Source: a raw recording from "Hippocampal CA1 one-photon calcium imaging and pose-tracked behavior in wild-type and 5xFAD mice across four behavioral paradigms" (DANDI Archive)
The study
The collection pairs miniscope imaging with tracked behaviour in open fields and a contextual fear task, to ask how CA1 cells represent place, movement, objects and context across days, genotypes and treatments (saline or the NMDA-receptor blocker MK-801).

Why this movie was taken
One of many sessions, not chosen for its content. Mouse F06, a freely moving 11-month-old 5xFAD (Alzheimer's model) male, is on its first 5-min exposure to the chamber, a week before any shock or injection in this task. GCaMP6s brightens as calcium rises in neurons. Left: fluorescence. Right: local dF/F above each pixel's 30th percentile, diffuse background removed, black 0 to white +56%; field-wide changes show only on the left. The clip covers 0-59.43 s, starting 41 s into the session; 178 frames, about 0.33 s apart, each averaging 10 raw frames, so fast events are blurred. Pixels 2.5 µm. Rigid motion correction; no bleaching correction. The animal is not visible; scored freezing: 0.0-0.4, 1.1-2.5, 4.3-6.5, 10.4-11.8, 12.4-14.4, 15.3-16.9, 17.8-18.8, 20.9-22.3, 22.6-25.0, 32.0-33.5, 36.8-38.6, 39.8-41.5, 42.4-44.0, 50.1-51.9, 54.4-57.1 s.

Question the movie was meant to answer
Which places in the CA1 field change in fluorescence, when, and does this relate to the mouse's moving or freezing?

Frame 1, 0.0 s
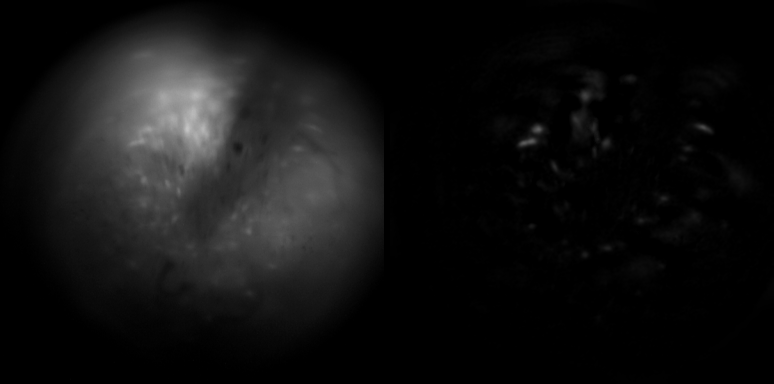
CA1 pyramidal cells lie in a thin, crowded sheet beneath the lens, driven by CA3 and entorhinal inputs and held in check by local interneurons. When a cell fires, especially in bursts, calcium enters through voltage-gated channels (and through NMDA receptors at active synapses), and GCaMP6s brightens, then fades over a second or more as the calcium is cleared. The CAG promoter is not specific to pyramidal cells, so some sources could be interneurons or glia. In other work, most CA1 cells stay silent at any given place, and a sparse set fires as place cells during movement. Here, a 5xFAD male is meeting a chamber for the first time, so the movie asks which cells become active and whether they follow moving or pausing. No shock has been given, so scored freezing probably means pausing or inspection rather than recalled fear.

At the start, within a scored freeze lasting to 0.4 s, activity is sparse. A few compact, soma-sized sources rise modestly above their own baselines, led by two neighbours at the edge of the brightest tissue, one of them elongated; fainter ones are scattered across both sides of the field. The dim broad patch nearby is probably out-of-focus cells or neuropil. Baseline fluorescence is strongest on one side of a dark band, probably a blood-filled vessel absorbing light, so that brightness likely reflects expression and focus rather than firing. Amyloid is not visible with this label.

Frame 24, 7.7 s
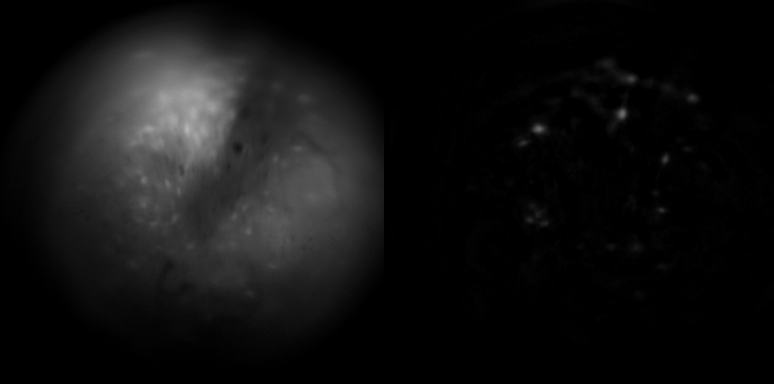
Different small groups of CA1 cells take turns being active, so calcium rises pass from one sparse set to the next rather than across the sheet. By 1.3 s an elongated source at the vessel edge and a close pair in the sheet below it have brightened; two sources beyond the vessel follow by 2.7 s. Most of these fade over the next few seconds, as expected if brief bursts end and calcium is cleared faster than it enters. One round soma stays raised throughout, with a small new rise about every 2 s, suggesting repeated firing; CA1 pyramidal cells are hyperactive in 5xFAD slices (PMC8204558), but one cell cannot show that here.

Single cells do not follow one behavioural state. The sources beyond the vessel rise mostly during a pause, and a cell near the top of the field rises during the 4.3-6.5 s freeze. A soma by the vessel brightens while the mouse moves, by 4.0 s, then dims and brightens again by 7.7 s, mostly after that freeze ends; its faint thin extension is probably a dendrite. The diffuse fluorescence of the whole field behaves differently: it falls by about 4% through the freeze and recovers once the mouse moves. Less activity in neuropil and out-of-focus cells could explain this, but blood flow or a small focus change could too.

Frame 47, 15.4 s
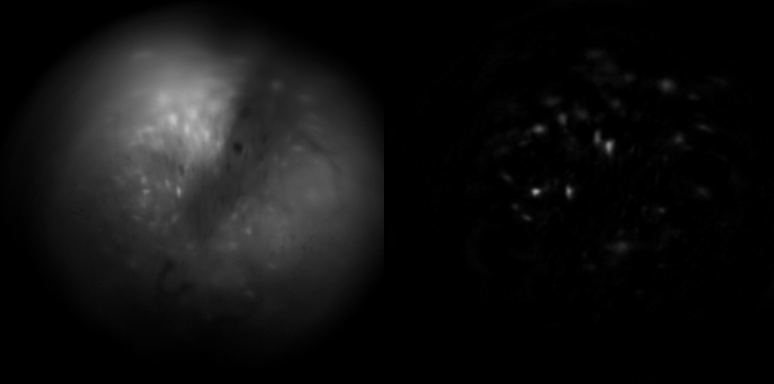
CA1 activity keeps passing between small groups, but some cells now fire again within seconds, and one does so in both behavioural states. The lower cell of the close pair that was active at 1.3 s, on the near side of the vessel, bursts again at 9.4-9.7 s while the mouse moves, this time without its partner. It has faded almost to baseline by 12.8 s, then brightens again by 14.1 s, within the 12.4-14.4 s freeze. The near-complete fall between peaks, halving in about 1.5 s, suggests three separate bursts so far rather than slow clearance of one. This argues against strict movement or pause tuning for this cell; a place or sensory input shared by these moments could explain it, but position is unknown, and so could rhythmic firing of its own.

The soma beside the vessel that peaked at 7.7 s fades over about 3 s, while different neighbours along the vessel edge take over, one pair by 10.4 s and another cell by 14.1 s. Activity is weaker at 11.4 and 12.8 s, yet recovers before the second freeze ends, so pausing does not simply silence the sheet. The field-wide fluorescence dips again in the first of these freezes but hardly changes over the second.

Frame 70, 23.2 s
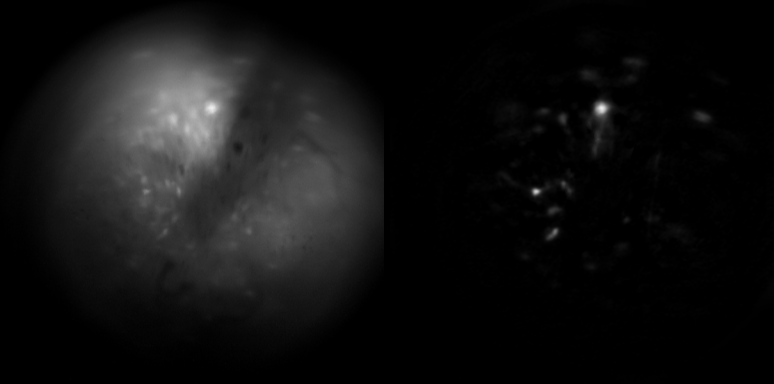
CA1 cells are now producing stronger calcium rises, in an overlapping succession. The cell near the vessel that has already burst three times bursts a fourth time at 17.8-18.1 s, as a freeze begins, then fades over about 3 s. A low neighbour below it climbs from 18.1 to 18.8 s, within the same freeze, so it was not recruited by renewed movement; it stays bright as the mouse moves off. That source is compact at first but elongated by 21.8 s, so an adjacent cell or its own process probably contributes.

By 23.2 s a large round soma at the vessel edge has brightened enough to show in raw fluorescence, along with a process trailing from it, probably a dendrite. Strong bursts can send spikes back into dendrites and open their calcium channels, though calcium in the process could also come from local synaptic input. The rise begins between 22.2 and 22.8 s, around the brief movement between two freezes, and continues into the second, so its trigger is unclear.

The round soma raised since the start has faded to about a fifth of its early signal. A different small soma, just outward of the repeating cell and active since 8.7 s, now brightens again every second or two through both pauses and movement, which suggests repeated short bursts and argues against an effect of one pause.

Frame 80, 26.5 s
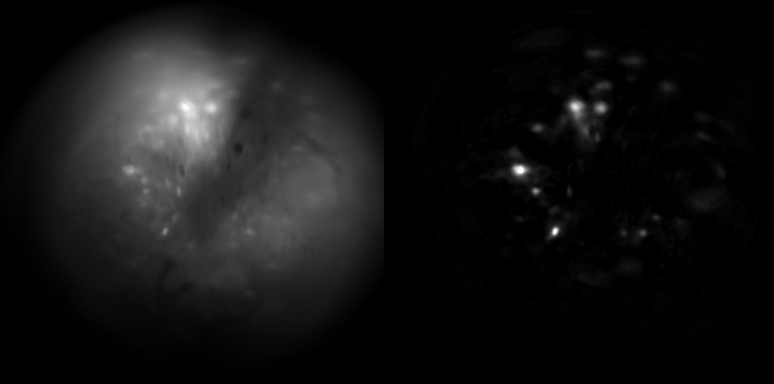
CA1 cells shift from one-by-one recruitment toward overlapping activity once the mouse moves again. During the freeze ending at 25.0 s, the repeating cell near the vessel bursts a fifth time by 23.8 s and a source beyond the vessel peaks around 24.2 s; both then fade. After movement resumes, a cell beside the large round soma climbs from 25.5 s and is strong by 26.5 s. Between 25.9 and 26.5 s, a cell at the outer side of the sheet and the low cell that burst at 18.5 s brighten abruptly. The low cell had faded almost to baseline, so this is probably a second burst rather than slow clearance of the first. Over the same 2 s the diffuse fluorescence of the whole field climbs by about 12%, so neuropil and out-of-focus cells probably become active too. Shared input at a new position or during movement could recruit them together, though chance overlap, and a blood-flow or focus contribution to the diffuse rise, remain possible.

The large round soma stays bright through 24.2 s, then declines slowly, whereas its trailing process has almost gone by 24.8 s. Thin dendrites usually clear calcium faster than somata, which supports a dendrite without proving that it belongs to this cell.

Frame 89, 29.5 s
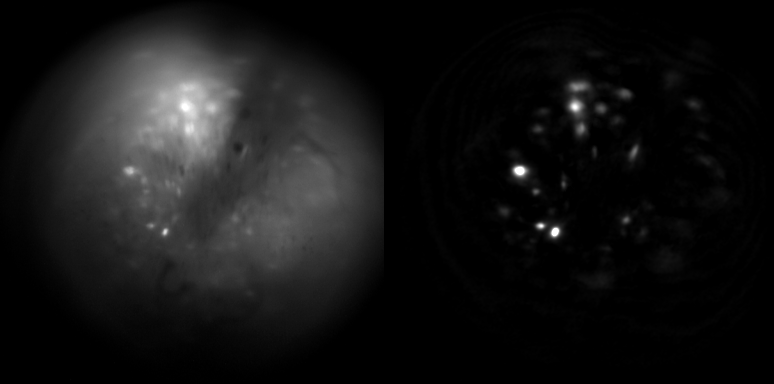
CA1 activity stays broad while the mouse keeps moving, but the first cells recruited are already past their peaks as others join. In raw fluorescence the outer cell peaks at about 120% above its baseline and the low cell at about 220%, both near 28 s, and each has lost about a fifth of that by 29.5 s. The apparent plateau in local dF/F is its display ceiling, so these cells have probably slowed their firing rather than sustained it, with calcium now being cleared over seconds.

A soma just below the cell beside the large round soma brightens by 27.5 s and then partly fades. By 28.2 s two more sources appear, one above this group and one at the vessel edge, and a neighbour of the low cell climbs from 28.2 to 28.9 s. These staggered onsets fit cells entering their firing fields as the mouse crosses new places, or a shared movement-related drive; without position, neither can be shown. Local inhibition probably keeps recruitment sparse, since most of the sheet stays quiet.

The streak beside the dark spot in the vessel, new at 29.2-29.5 s, could be a process, but residual tissue motion could also produce it.

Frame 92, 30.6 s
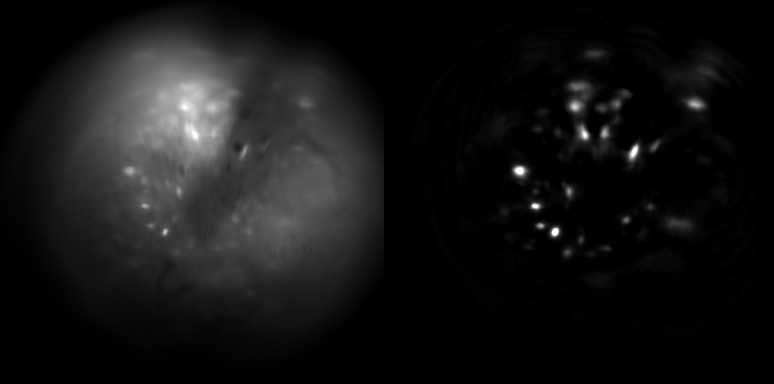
CA1 recruitment widens on both sides of the vessel within about a second, while the mouse still moves. A cell beyond the vessel leads, already climbing by 29.9 s. By 30.2 s it has strengthened, and two elongated sources below the bright somata, a streak across the vessel and a soma just above the low pair have joined it. Most are brighter still at 30.6 s, when the repeating cell near the vessel bursts a sixth time. About seven sources start to rise within two successive frames, which is more than usual here but no more than independent bursts at these cells' own rates produce by chance. A shared excitatory volley, or a new place or sensory cue, is therefore possible rather than shown. In other work, CA1 ensembles do fire together within about 25 ms during novel exploration, in both movement and immobility (PMC12517686); frame averaging hides that scale here.

The outer and low cells remain bright but have fallen to about two thirds of their raw peaks, so the new group overlaps their decay. They hold position, and the streak beside the dark spot strengthens in place and in raw fluorescence, making calcium in a cell or process likelier than motion.

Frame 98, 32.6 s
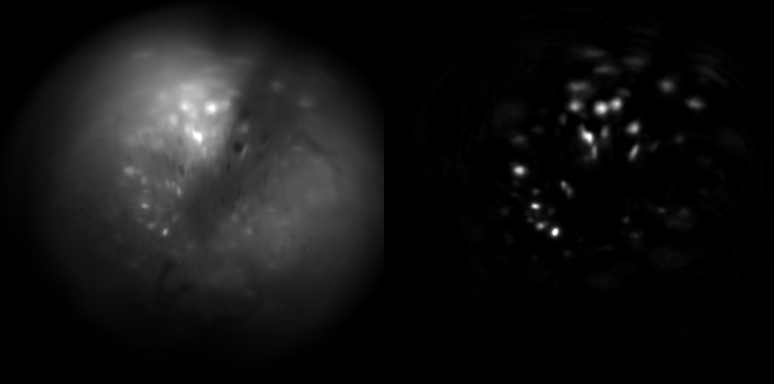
CA1 activity turns over again: the cells recruited by 30.6 s fade while a second, larger group begins to rise just before the mouse pauses. The cell beyond the vessel and the streak across it decline gradually from about 31 s, as expected when bursts stop and calcium is cleared. The outer and low cells fade as well; in raw fluorescence the low cell, though still at the display ceiling until about 30 s, has fallen to less than half its peak by 32.6 s, so it need not be firing.

About a dozen places start to rise in the two frames at 31.6 and 31.9 s, more than independent bursts would give by chance, which suggests a common drive. One soma of a close pair at the vessel edge leads, climbing from 31.2 to 31.6 s. The other, which is the large round soma of 23 s bursting again, follows from 31.9 s with a source on the vessel above the streak and a cell beyond it, while a small elongated source appears below the bright somata by 31.6 s. Several keep brightening to 32.6 s, into the freeze that begins at 32.0 s. Scored freezing therefore did not trigger the first of them; slowing, a new position or inspection of a cue could. The continued climb may mean firing through the pause, though GCaMP6s's slow rise contributes. Meanwhile the diffuse field-wide signal drops as the pause begins.

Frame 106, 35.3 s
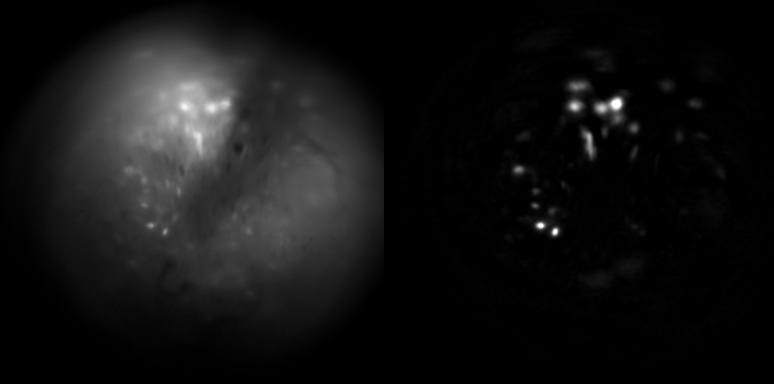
CA1 activity is split: the older group keeps losing calcium while a few single cells burst hard as the mouse moves again. Calcium in the outer cell, the cells beyond the vessel and both sources on it falls gradually from the late freeze into movement after 33.5 s. The diffuse field-wide signal, which fell about 7% during the freeze, stays flat, so resumed movement does not by itself recruit the sheet widely, unlike near 26 s.

Around the end of the freeze, by 33.6 s, the separate sources below the bright somata are joined by one elongated signal with faint branches, while nearby sources hold position. The branches fade by 34.2 s, before the main segment. This fits a strong burst spreading calcium into a dendrite, though overlapping neighbours or local synaptic input could contribute.

During movement, the low cell's neighbour climbs from about 30% to 100% above baseline between 33.6 and 34.9 s, its second burst. Over the same second one soma of the close vessel-edge pair jumps from about 30% to 80%, while its partner, the large round soma, fades. Such divergence suggests the two receive different inputs or inhibition; place tuning is possible but untested.

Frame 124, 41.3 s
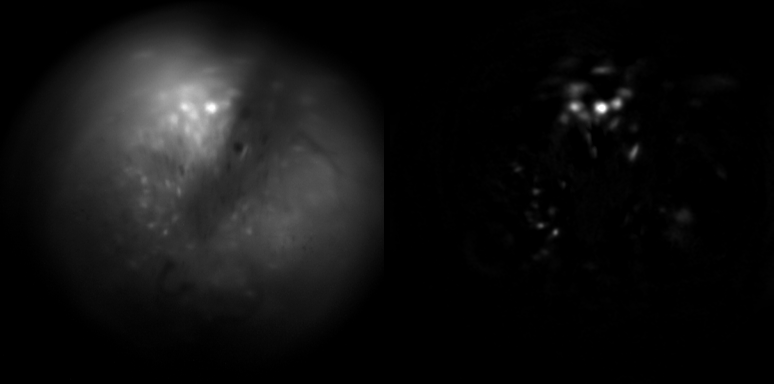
CA1 activity keeps handing over between neighbours across two pauses. In the close vessel-edge pair, the soma that jumped by 34.9 s slowly declines, while its partner, the large round soma of 23 s, climbs twice: from 36.3 s, during movement just before the first freeze, and again from 39.6 s around the start of the second, when it is still bright. The low cell's neighbour, long sustained, dims clearly from 37.3 s on, so its firing has probably slowed or stopped; the low cell itself has been fading since about 28 s.

Between these groups, the close pair of cells that fired together at 1.3 s does so again: both rise by 36.3 s, peak at 36.6-36.9 s as the first freeze begins, then fade. For the lower one this is a seventh burst, so neither state excludes it. The streak beside the vessel's dark spot rises again between 38.3 and 38.6 s, as the first freeze ends, about 9 s after its first event; recurrent input is possible, but two events prove no tuning. Small sources around the bright somata emerge by 40.3 s, during the second freeze. Field-wide fluorescence again drops by about 7% over the first pause.

The elongated signal's lower segment strengthens as its upper part fades, so it probably includes more than one cell or process, not just the single dendrite suggested earlier.

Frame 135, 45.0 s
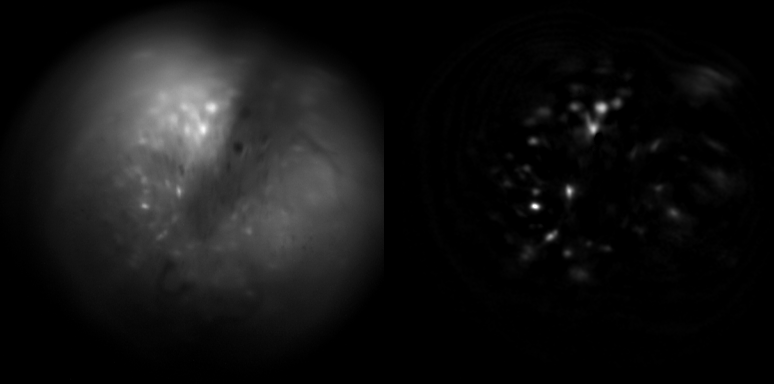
CA1 activity goes from a quiet handover to another broad recruitment within about a second after the mouse starts moving again. In the outer part of the sheet, one soma begins to rise by 42.0 s, before the freeze at 42.4 s, and fades slowly from 43.0 s. A lower neighbour, which also burst at 30.2 s, rises by 42.6 s, near freeze onset. Its raw signal peaks at 43.0-43.3 s, eases, then holds level from 44.3 to 45.3 s, so it probably fires again late in this period. Meanwhile the bright vessel-edge soma and the streak decline as calcium clears.

Between 44.3 and 45.0 s, a V-shaped source below the bright somata, two sources lower along the vessel and weaker ones beyond it rise together. The upper of the two lower ones is the repeating cell, in its eighth burst, so its part in the group may be coincidence. The diffuse signal of the whole field, lowered during the freeze, climbs at the same time. Shared excitation could explain this. The V may be a soma with calcium-filled dendrites, or overlapping cells. It and the repeating cell also brighten in raw fluorescence, supporting real calcium rises; faint contours elsewhere suggest slight tissue motion, so the weakest sources are less certain.

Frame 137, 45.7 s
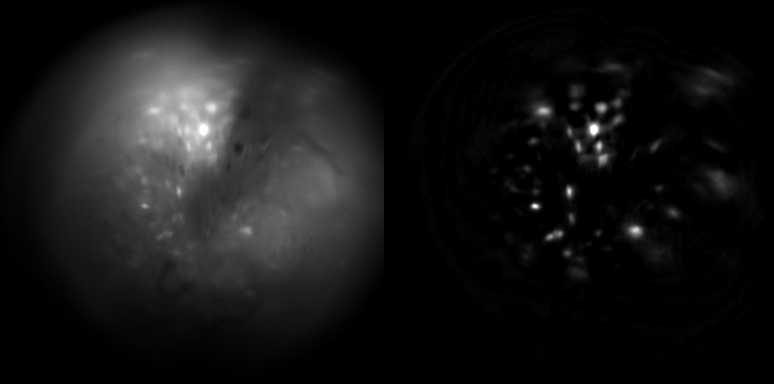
CA1 recruitment keeps building while the mouse moves, with successive cells joining over more than a second rather than in a single brief volley. By 45.3 s two elongated sources beside the V-shaped one, a cell toward the outer sheet and another beyond the vessel have risen. By 45.7 s the last two are stronger, also in raw fluorescence, and two more sources appear just below the V, with another below the upper of the two lower vessel-side cells. Sustained shared excitation could draw in cells as each reaches threshold; entry into a new place is equally possible.

The vertex of the V becomes an intense round soma while its clearest arm fades. This favours a soma with a dendrite that clears calcium sooner, although overlapping processes remain possible. The soma's continued rise probably reflects ongoing firing plus GCaMP6s's slow rise. The intense outer cell dims slightly, so recruitment is not a uniform gain across the sheet.

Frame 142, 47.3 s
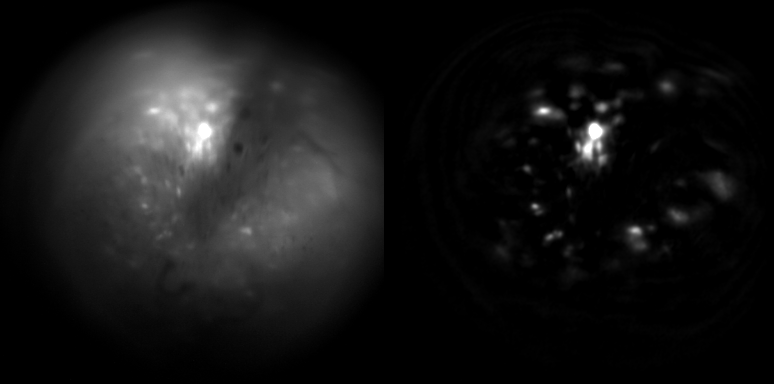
CA1 activity becomes concentrated in a few strongly firing cells while new ones are recruited around them, with the mouse still moving. The round soma at the V's vertex looks larger and more intense through 47.0 s, but it has been at the display ceiling in both local dF/F and raw fluorescence since about 45.7 s, so its calcium is high and its further course cannot be read; the growth partly reflects scattered light. A diffuse signal beneath it at 47.0 s becomes an intense elongated source by 47.3 s, where the elongated signal of 33.6 s lay. A second event at the same place, once without the round soma and now 2 s after it, favours a neighbouring cell bursting, though a delayed dendritic calcium event remains possible.

The cell toward the outer sheet strengthens by 46.3 s and gains a side extension, either a process or an overlapping cell. Meanwhile the two lower vessel-side cells, the previously intense outer cell and the streak fade, showing that continued movement does not sustain every cell. Beyond the vessel, one source and a neighbour below the persistently bright cell strengthen from 47.0 s, and another appears higher up at 47.3 s. These staggered onsets fit changing spatial or sensory input, but location remains untested.

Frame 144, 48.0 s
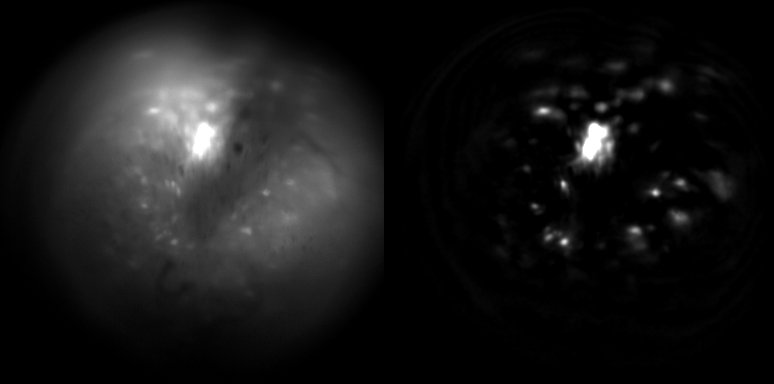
CA1 recruitment spreads to both sides of the vessel again while the strongest local cluster keeps firing, all during movement. The elongated source beneath the round soma strengthens through 47.7 s and by 48.0 s matches the soma across a broad area, also in raw fluorescence. That favours a second bursting cell over a delayed dendritic event, since thin dendrites rarely outshine a soma this widely. A side lobe beside the round soma appears at 47.7 s, probably another neighbour. The two main sources merge partly through display saturation and scattered light, so this is not evidence of calcium passing between cells.

Four smaller sources also emerge by 47.7 s: two beyond the vessel, an elongated one along its near edge and one low in the sheet. All but the upper of the far pair brighten further by 48.0 s. Their shared onset suggests common excitation, as near 30.6 s, though a new place or cue could supply it. The outer-sheet cell dims slightly, so the drive remains selective.

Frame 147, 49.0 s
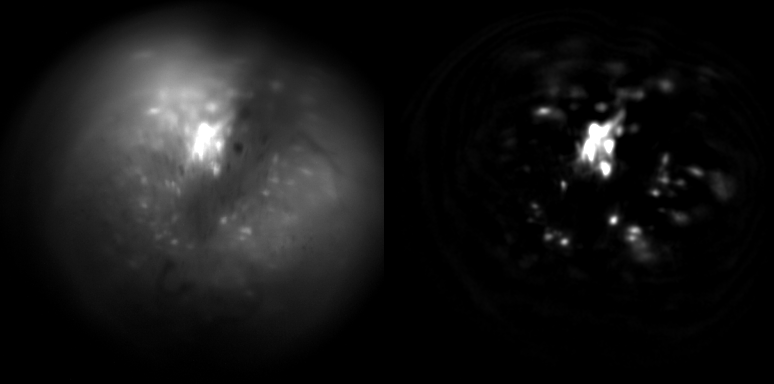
CA1 activity passes from the strongest pair to immediate neighbours, while separate cells beyond the vessel join, still during movement. The elongated source beneath the round soma narrows and shows two limbs by 49.0 s; as its saturation eases, it looks like overlapping cells or a branched process rather than one cell. Beside it, one compact source climbs from 48.3 s and another below appears by 48.7 s. Both are intense by 49.0 s, also in raw fluorescence, so these are probably bursting somata; the upper one had burst alone at 14.1-14.4 s, so its firing does not depend on this cluster.

The round soma's side lobe, taken earlier for a neighbour, becomes continuous with an oblique process that strengthens by 48.7 s. This fits a cell whose burst loads its dendrite with calcium, though the process could belong to the round soma.

Across the vessel, a compact cell at its edge rises from 48.3 s, and a short chain of small sources appears abruptly at 49.0 s, either clustered cells or one process. Other sources dim, so recruitment remains selective; changing place input or common excitation could drive it. In other work, strong viral expression of GCaMP can itself cause slow calcium waves that recruit neighbouring CA1 cells at 5-25 µm/s (PMC11265795). Here the lower soma, about 100 µm from the round one, lights up 4 s after it, near the top of that range, but there is no clean advancing front, so this stays a guess.

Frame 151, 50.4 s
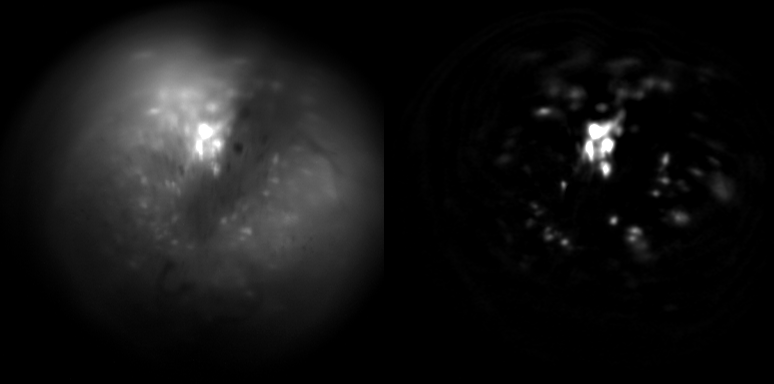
CA1 activity stops expanding and begins to decay before the mouse pauses, so the freeze at 50.1 s cannot have triggered the decline, although slowing beforehand might. The diffuse field-wide signal turns down from about 48 s and the local sources from 49.0 s. The elongated source beneath the round soma narrows from 49.4 s, and its side limb and the faint branches below it fade by 50.4 s. The compact cell at the vessel edge, the chain beyond the vessel and the low pair in the sheet also dim gradually, as expected when bursts end and calcium is pumped out and buffered over seconds.

Decay is uneven. The oblique process beside the round soma weakens, but the soma itself is still at the display ceiling in raw fluorescence too, so faster clearance in a thin dendrite cannot be judged here. Of the two bursting somata, the upper holds at nearly 80% above baseline from 49.4 to 50.4 s, so it is probably still firing, whereas the lower falls from about 105% at 49.0 s to 78% at 50.4 s.

A few diffuse sources toward the top of the field and one beyond the vessel strengthen modestly by 50.0-50.4 s, probably out-of-focus cells, so recruitment has slowed but not ended.

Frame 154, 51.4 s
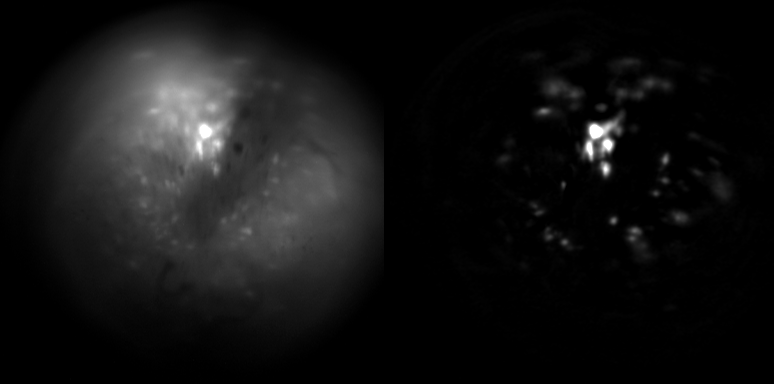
CA1 activity continues to run down during the freeze, with no burst of new recruitment, so the sheet is mostly clearing calcium left from the preceding movement. The elongated source, the two somata beside and below it, and the cells beyond the vessel all dim smoothly between 50.4 and 51.4 s while holding position, and the diffuse signal of the whole field keeps falling, by about 9% from 50.0 s to the end of the pause. This shared, gradual fall fits bursts ending while pumps and exchangers extrude calcium, with GCaMP6s's slow unbinding prolonging the signal. Active inhibition during the pause is possible, but the decline began before it.

The round soma remains at the display ceiling, also in raw fluorescence, so it may still be firing, or simply have started from a higher peak. Its oblique neighbour dims but persists, so it could be an overlapping cell or a thicker dendrite rather than a thin process that clears quickly. One diffuse source toward the top of the field strengthens slightly against the trend, probably an out-of-focus cell or group still receiving drive while the mouse pauses.

